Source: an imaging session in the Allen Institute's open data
# When the mouse sits still, a small group of layer 1 interneurons slowly grows active

Thirty-seven minutes into a training session, a mouse gave up on its task and began to sit still for a minute or more at a time. During these rests, most inhibitory neurons in its primary visual cortex became quieter. But just under the brain's surface, about one in six did the opposite. These cells climbed together over some 40 seconds of stillness, and often sank again shortly before the animal stirred.

The visual work of the inhibitory network meanwhile carried on. Its cells signalled each change in the stimulus about as reliably after the mouse quit as before. They also answered repeated flashes with an odd signature: a lull after the picture appeared, a peak as it vanished, and an echo a fifth of a second later.

## The circuit and the experiment

Cortical inhibition comes from several families of cells. Parvalbumin cells restrain the cell bodies of excitatory neurons, somatostatin cells restrain their dendrites, and VIP cells mainly inhibit other interneurons. Layer 1, the outermost sheet, has its own interneurons, including neurogliaform cells. They sit among the dendritic tips where feedback from other brain areas arrives.

Here all inhibitory families carried the calcium indicator jGCaMP8s, with nothing to tell them apart. A two-photon microscope followed 796 cell bodies, after removal of 30 probable duplicates, in eight planes 40 to 261 µm deep, each about 11 times a second. I treat the two top planes as layer 1 and the others as layer 2/3. Activity is given as percentage change in fluorescence (ΔF/F), and differences in percentage points. Neuropil means the mesh of labelled fibres between the cell bodies.

The mouse, a six-month-old female, was at an early stage of learning to detect changes. A horizontal or vertical grating flashed for 250 ms every 750 ms, 4,803 times in an hour. On 290 occasions the orientation switched, and a prompt lick earned water. Water came free with 23 of these changes: the first five, and any that followed ten misses in a row.

While working, the mouse caught 50 of 143 changes (35%), against a lick rate of 11% on comparable repeats. It started poorly, catching 8 of 62 in the first 15 minutes and then 42 of 81. After minute 37 it caught 2 of 124. It never ran, though it often shuffled on its wheel. All measurements below come from this one session.

## 1. Layer 1 holds a group of rest cells

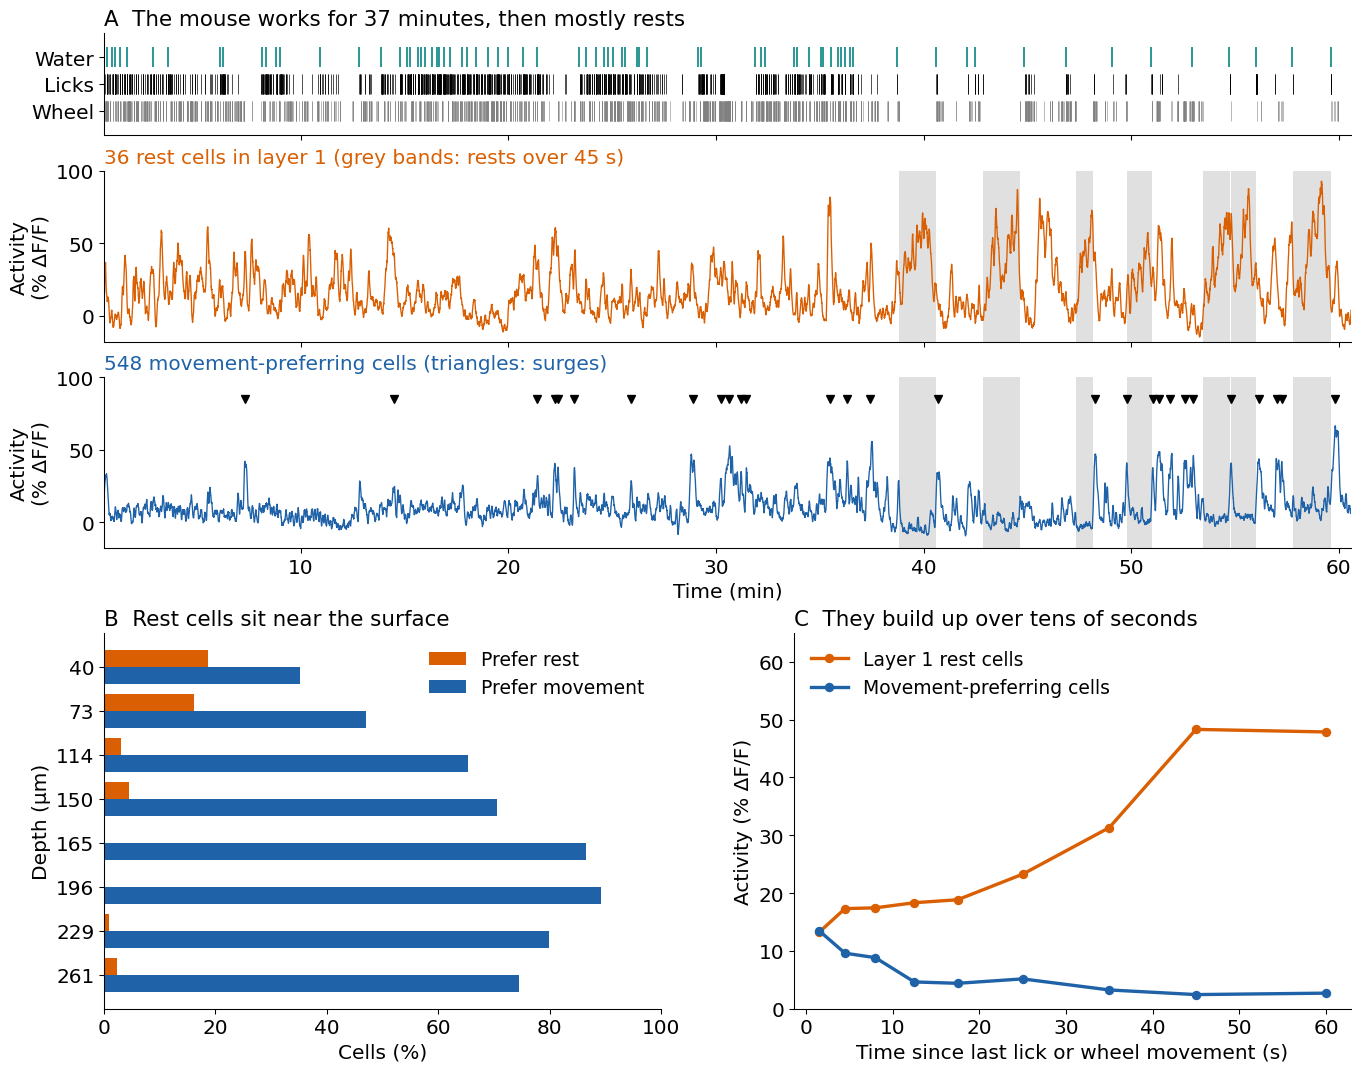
Most interneurons followed the body. In all, 548 cells (69%) were more active within 3 seconds of a lick or wheel movement than after 10 seconds of stillness. Only 46 preferred stillness, where chance would give about four on average. These rest cells made up 17% of layer 1 (36 of 208) but only 1.7% of the deeper cells (10 of 588). Even in layer 1 they were a minority, since 42% of cells there preferred movement.

The two groups ran on different clocks. Movement-preferring cells fell from 14% to about 5% within 10 to 15 seconds of the last movement. The layer 1 rest cells started at 13%, changed little for 20 seconds, and then climbed to an average of 49% beyond 40 seconds. Quitting alone did not raise them, for they still averaged only 14% just after a movement. They rose in all seven rests that lasted over 45 seconds, and were lower after each one ended. In five of the seven, however, they had lost over half their peak before any lick or clear wheel movement.

The rest cells behaved as one dispersed team. Their second-to-second fluctuations correlated at 0.57 on average, and still at 0.54 for pairs more than 200 µm apart. With other cells less than 40 µm away, the correlation was only 0.17.

Optical artefacts explain this poorly. All 36 cells brightened in raw fluorescence during long rests, by 19% on average, while the neuropil around them dimmed by 2%. The focus ended the hour within 1.5 µm of where it began. Nor did the preference arise only late in the hour: of the 40 cells that most favoured stillness while the mouse worked, 27 lay in layer 1 and 31 kept that preference afterwards.

These cells are not simply the mirror image of the majority, however. Their average correlation with movement-preferring cells was 0.02, not negative. They also had brief bouts of activity while the mouse worked, some as high as in the long rests. They seem to follow a second internal variable, which long stillness favours.

Other work offers candidates. Bugeon and colleagues (2022, Nature) identified interneurons in visual cortex by their genes. Their Lamp5 family, which includes neurogliaform cells, was on average more active during running. But one neurogliaform subtype preferred the resting, synchronised state, as did a putative layer 1 type of VIP cell. The rest cells could be either. My guess is that their slow rise reflects a waning neuromodulator as the animal grows drowsy, and that they then damp feedback onto dendrites. Neither drowsiness nor that effect was measured.

## 2. A repeated flash evokes a lull, a late peak and an echo

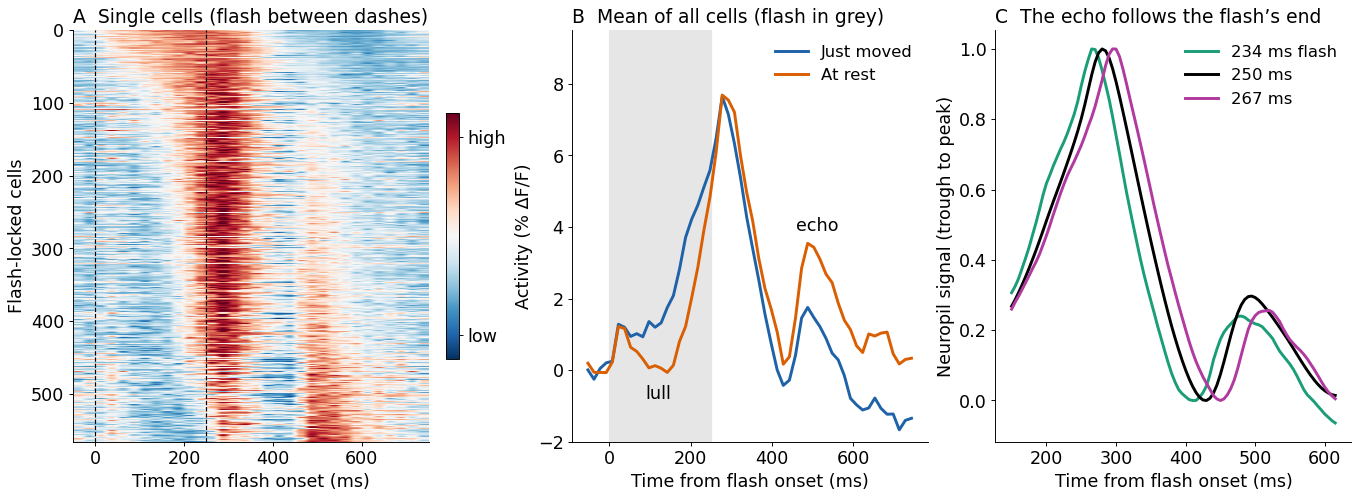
Of all cells, 566 (71%) had a clearly reproducible time course around repeated flashes. Few simply switched on with the picture. The population gave a blip of about 1 point at onset and then stalled until about 150 ms. It climbed through the rest of the flash to a peak of 7.8 points at 280 ms, just after the grating disappeared. Of the 566 cells, 463 peaked between 200 and 350 ms. Activity then fell to baseline by 430 ms and rebounded to 2.8 points at 490 ms, on a blank screen.

These times follow the stimulus log. The first blip comes only about 15 ms after logged onset, too soon for a signal from the retina, so true latencies are probably some 30 ms longer. The intervals are unaffected.

The echo appeared in 328 cells (41%), at every depth. It remained in most of them even with the whole surrounding neuropil signal subtracted. A largely different set of 184 cells rose early, during the population's lull, while 231 dipped. Early risers made up 7% of layer 1 and about a third of the cells below 160 µm, and only about a fifth of them echoed.

Rest sharpened the pattern. The early rise averaged 1.5 points just after a movement and 0.1 at rest. The echo's average height above the preceding dip grew from 1.3 to 2.4 points, a difference also present within the working period alone. Of the 46 rest cells, 72% echoed.

An accident of the display shows what times the echo. On 47 flashes the grating stayed on 17 ms too long, and the neuropil's echo came 20 ms later (95% interval 16 to 26). On 23 flashes it began late and was 17 ms too brief, and the echo followed its onset 18 ms sooner (12 to 28). So the grating's disappearance sets the clock.

The 210 ms from peak to echo corresponds to about 5 Hz. Familiar gratings are known to evoke 5 Hz oscillations in mouse visual cortex, along with reduced firing at stimulus onset (Gao, Lim and Chubykin, 2021, Journal of Neuroscience). The echo may be one beat of that rhythm: a volley of activity, a wave of inhibition, then a rebound in cortex or thalamus. But it had no comparable second beat before the next flash, so a delayed response to stimulus offset fits too. One session cannot show whether familiarity produced it.

## 3. A new orientation fills the lull, for one flash

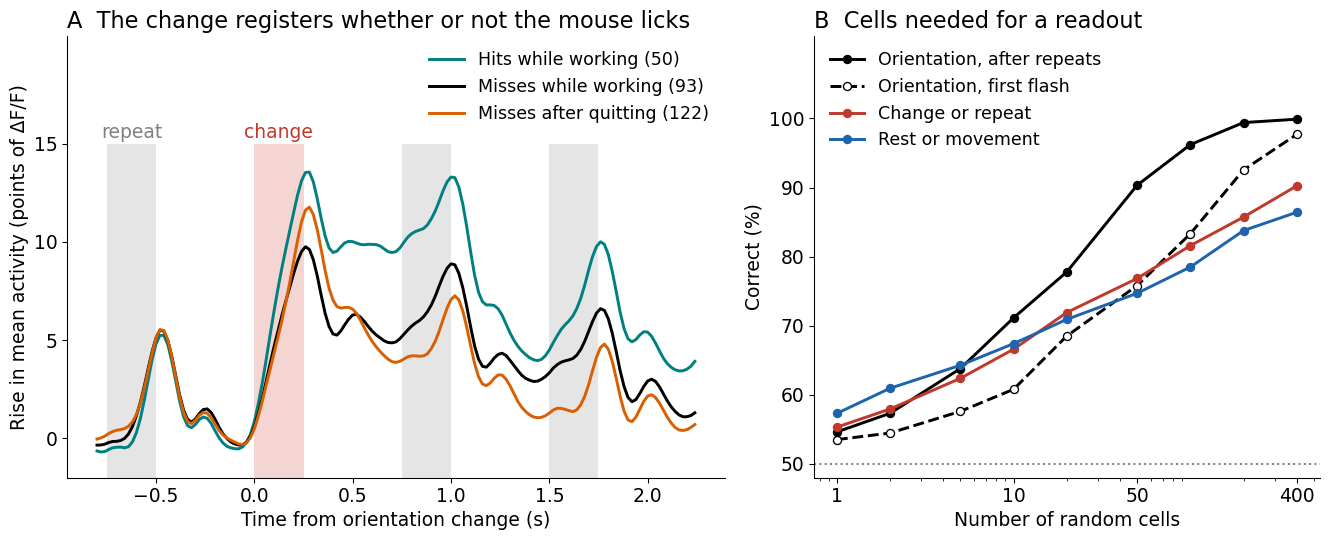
A change tripled the average response, from 2.9 to 8.6 points. The response was significantly larger in 383 cells (48%) and significantly smaller in none. The extra activity reached half its full size about 75 ms after logged onset, long before the typical rewarded lick at 480 ms. It did not need movement. On 140 missed changes with no lick or wheel movement nearby, the response still went from 2.5 to 7.7 points.

Much of the difference arose in the lull. Between 80 and 150 ms, a new orientation raised activity by 5.3 points. Its second presentation raised it by only 0.8, and later ones by 0.7 to 1.1. This early response thus adapted almost fully after one flash. The raised level that the change left behind faded over the next three or four flashes.

The hour brought little further adaptation. The late rise to repeats stayed between 4.3 and 5.2 points in every ten-minute stretch. With the mouse still, the echo's average height was 2.0, 2.1 and 2.3 points in successive thirds of the session.

Among the cells that favoured changes, 93% did so for both directions of switch. The likely mechanism is that repetition weakens the excitatory inputs tuned to the current orientation. A switch recruits rested inputs, and interneurons that pool many orientations respond either way. This needs no prediction, and the session cannot separate such adaptation from surprise.

## 4. The cells register the changes that the mouse ignores

A linear readout of all cells, tested on trials it had not learned from, told a change from the preceding repeat 92% of the time. Shuffled labels gave 49%. It flagged 92% of the changes the mouse caught, 88% of those missed while working, and 89% of those missed after quitting. It wrongly flagged 6% of repeats. So when the hit rate collapsed from 35% to 2%, the signal in these cells survived.

Hits were not identical to misses. During the working period, activity rose by 10.7 points on hits and 7.6 on misses. The gap remained when trials started from the same level. It need not mean better seeing, because the network also stirs before licks made with no change on the screen.

The rest cells seemed at first to forecast failure. The mouse caught 50% of changes when they were in their lowest third of activity, and 23% when they were in their highest. That link was no longer reliable once recent licking, movement and time in the session were allowed for (p = 0.19). The cells mark a state in which the mouse responds less, but nothing here shows that they cause it. The failure to act probably arises downstream, in circuits for motivation and choice.

## 5. Modest preferences add up to a reliable orientation signal

Interneurons are usually broadly tuned, yet 352 cells (44%) reliably distinguished the two orientations. The share rose from 30% in layer 1 to about 60% in the two deepest planes. Differences were modest, with a median of 7 points, but they added up. Once a grating had repeated a few times, 20 random cells gave its orientation 77% of the time, 50 cells about 90%, and 100 cells 97%. A readout learned in the first 20 minutes was essentially perfect in the last 20.

That accuracy draws on calcium built up over several flashes. From the response to a grating's first flash alone, 50 cells reached 76% and 200 cells 93%. Fifty cells did about as well on other facts, reporting change versus repeat at 77% and rest versus movement at 76%. The whole population reached 88% on the latter.

Each orientation also came in two versions rotated by 180 degrees, which presumably shifts the bars. The population told these apart at 90% for one orientation and 99% for the other. These cells therefore keep detail that the task does not reward, probably inherited from small biases in the excitatory cells that feed them.

The orientation signal also lingered. It could be read almost perfectly from the blank between flashes, and on a change flash a readout trained on repeats named the old orientation two times in three. This looks like a memory, but slowly clearing calcium is enough to explain the lag. Estimated firing, with the slow decay removed, gave the new orientation on 99% of change flashes.

## 6. The network stirs about 400 ms before a lick, and so does the body

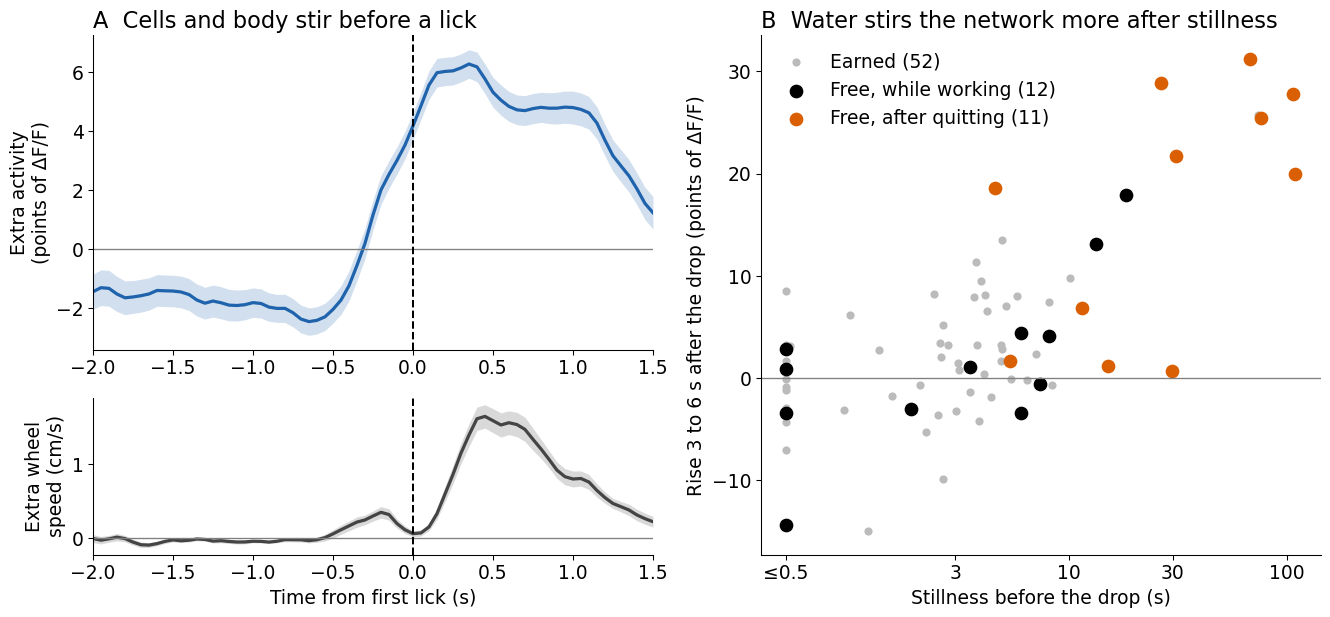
During the working period, the mouse began 172 licking bouts well away from any change. Compared with lick-free moments at the same point in the flash cycle, the network was about 2 points quieter in the second or two beforehand, perhaps partly because bouts follow a pause. About 400 ms before the tongue touched the spout, it began to rise. It had gained 4.6 points by 250 to 100 ms before contact, with 344 cells rising and 29 falling. In that window the population predicted the lick with 85% accuracy. At 900 to 600 ms before contact it was near chance, at 52%.

This is weak evidence for a decision signal. Tiny wheel movements began at least as early, and 400 to 250 ms before contact the wheel predicted the lick as well as all the cells did. The rise persisted in 114 bouts without any clear wheel movement, but posture and face could not be examined. The cells most likely receive a broadcast of movement or arousal as the action begins.

Few of the mistaken licks followed anything like an illusory change. The readout flagged 13% of the repeats just before them as changes, against 6% of similar repeats and about 90% of real changes. The excess came from flashes followed within half a second by the lick, so it may be the same stirring.

## 7. Large surges become common after the first 20 minutes

The largest events in the network dwarfed the flash responses. On 28 occasions, the median cell rose from its usual 6% to above 20% and stayed there for more than 3 seconds. These surges typically lasted 8 seconds and at most 24. They lifted 91% of cells by more than 5 points, though the rest cells joined only some of them. Raw fluorescence rose in 99% of cells, which a shift of focus would hardly produce.

Only 2 surges fell in the first 20 minutes, against 13 in each later third. They did not wait for the mouse to quit. Half came before minute 37, and they filled about a tenth of the time both in the last 17 minutes of work and afterwards. Nor does the amount of movement explain their increase, because the wheel was in motion 12% of the time in the first third and only 4% in the last. Most surges began near some movement, but the wheel was still for 83% of their duration.

Water could set off a similar swell. While the mouse worked, a free drop left activity 1.6 points higher 3 to 6 seconds later, the same as an earned drop. After it quit, a free drop raised activity by 17 points from a similar baseline (12 and 11 drops; p = 0.005). Most of that difference went with how long the mouse had been still. Free drops that followed more than 10 seconds of stillness raised activity by 18 points, and the others by less than 1. The two that followed such a pause during work gave 13 and 18 points.

A plausible reading is that the surges are abrupt rousings, which grow larger when the animal has first settled. Bursts of acetylcholine or noradrenaline could drive so many interneurons at once. Bouts of grooming that leave the wheel still are another possibility.

## What this adds up to

In this mouse, the inhibitory network carried two things at once. Fast responses, richer in layer 2/3, reported the grating and its changes throughout the hour. Slow and much larger swings followed the animal's movement and stillness, with surges becoming common well before it stopped working. Layer 1 contained a distinct team that was most active, on average, when the animal had been still the longest.

The long rests were few and all came late, and neither pupil size nor excitatory cells could be examined. The most useful next step would be to read the gene expression of those 36 rest cells and learn whether they form a single cell type.

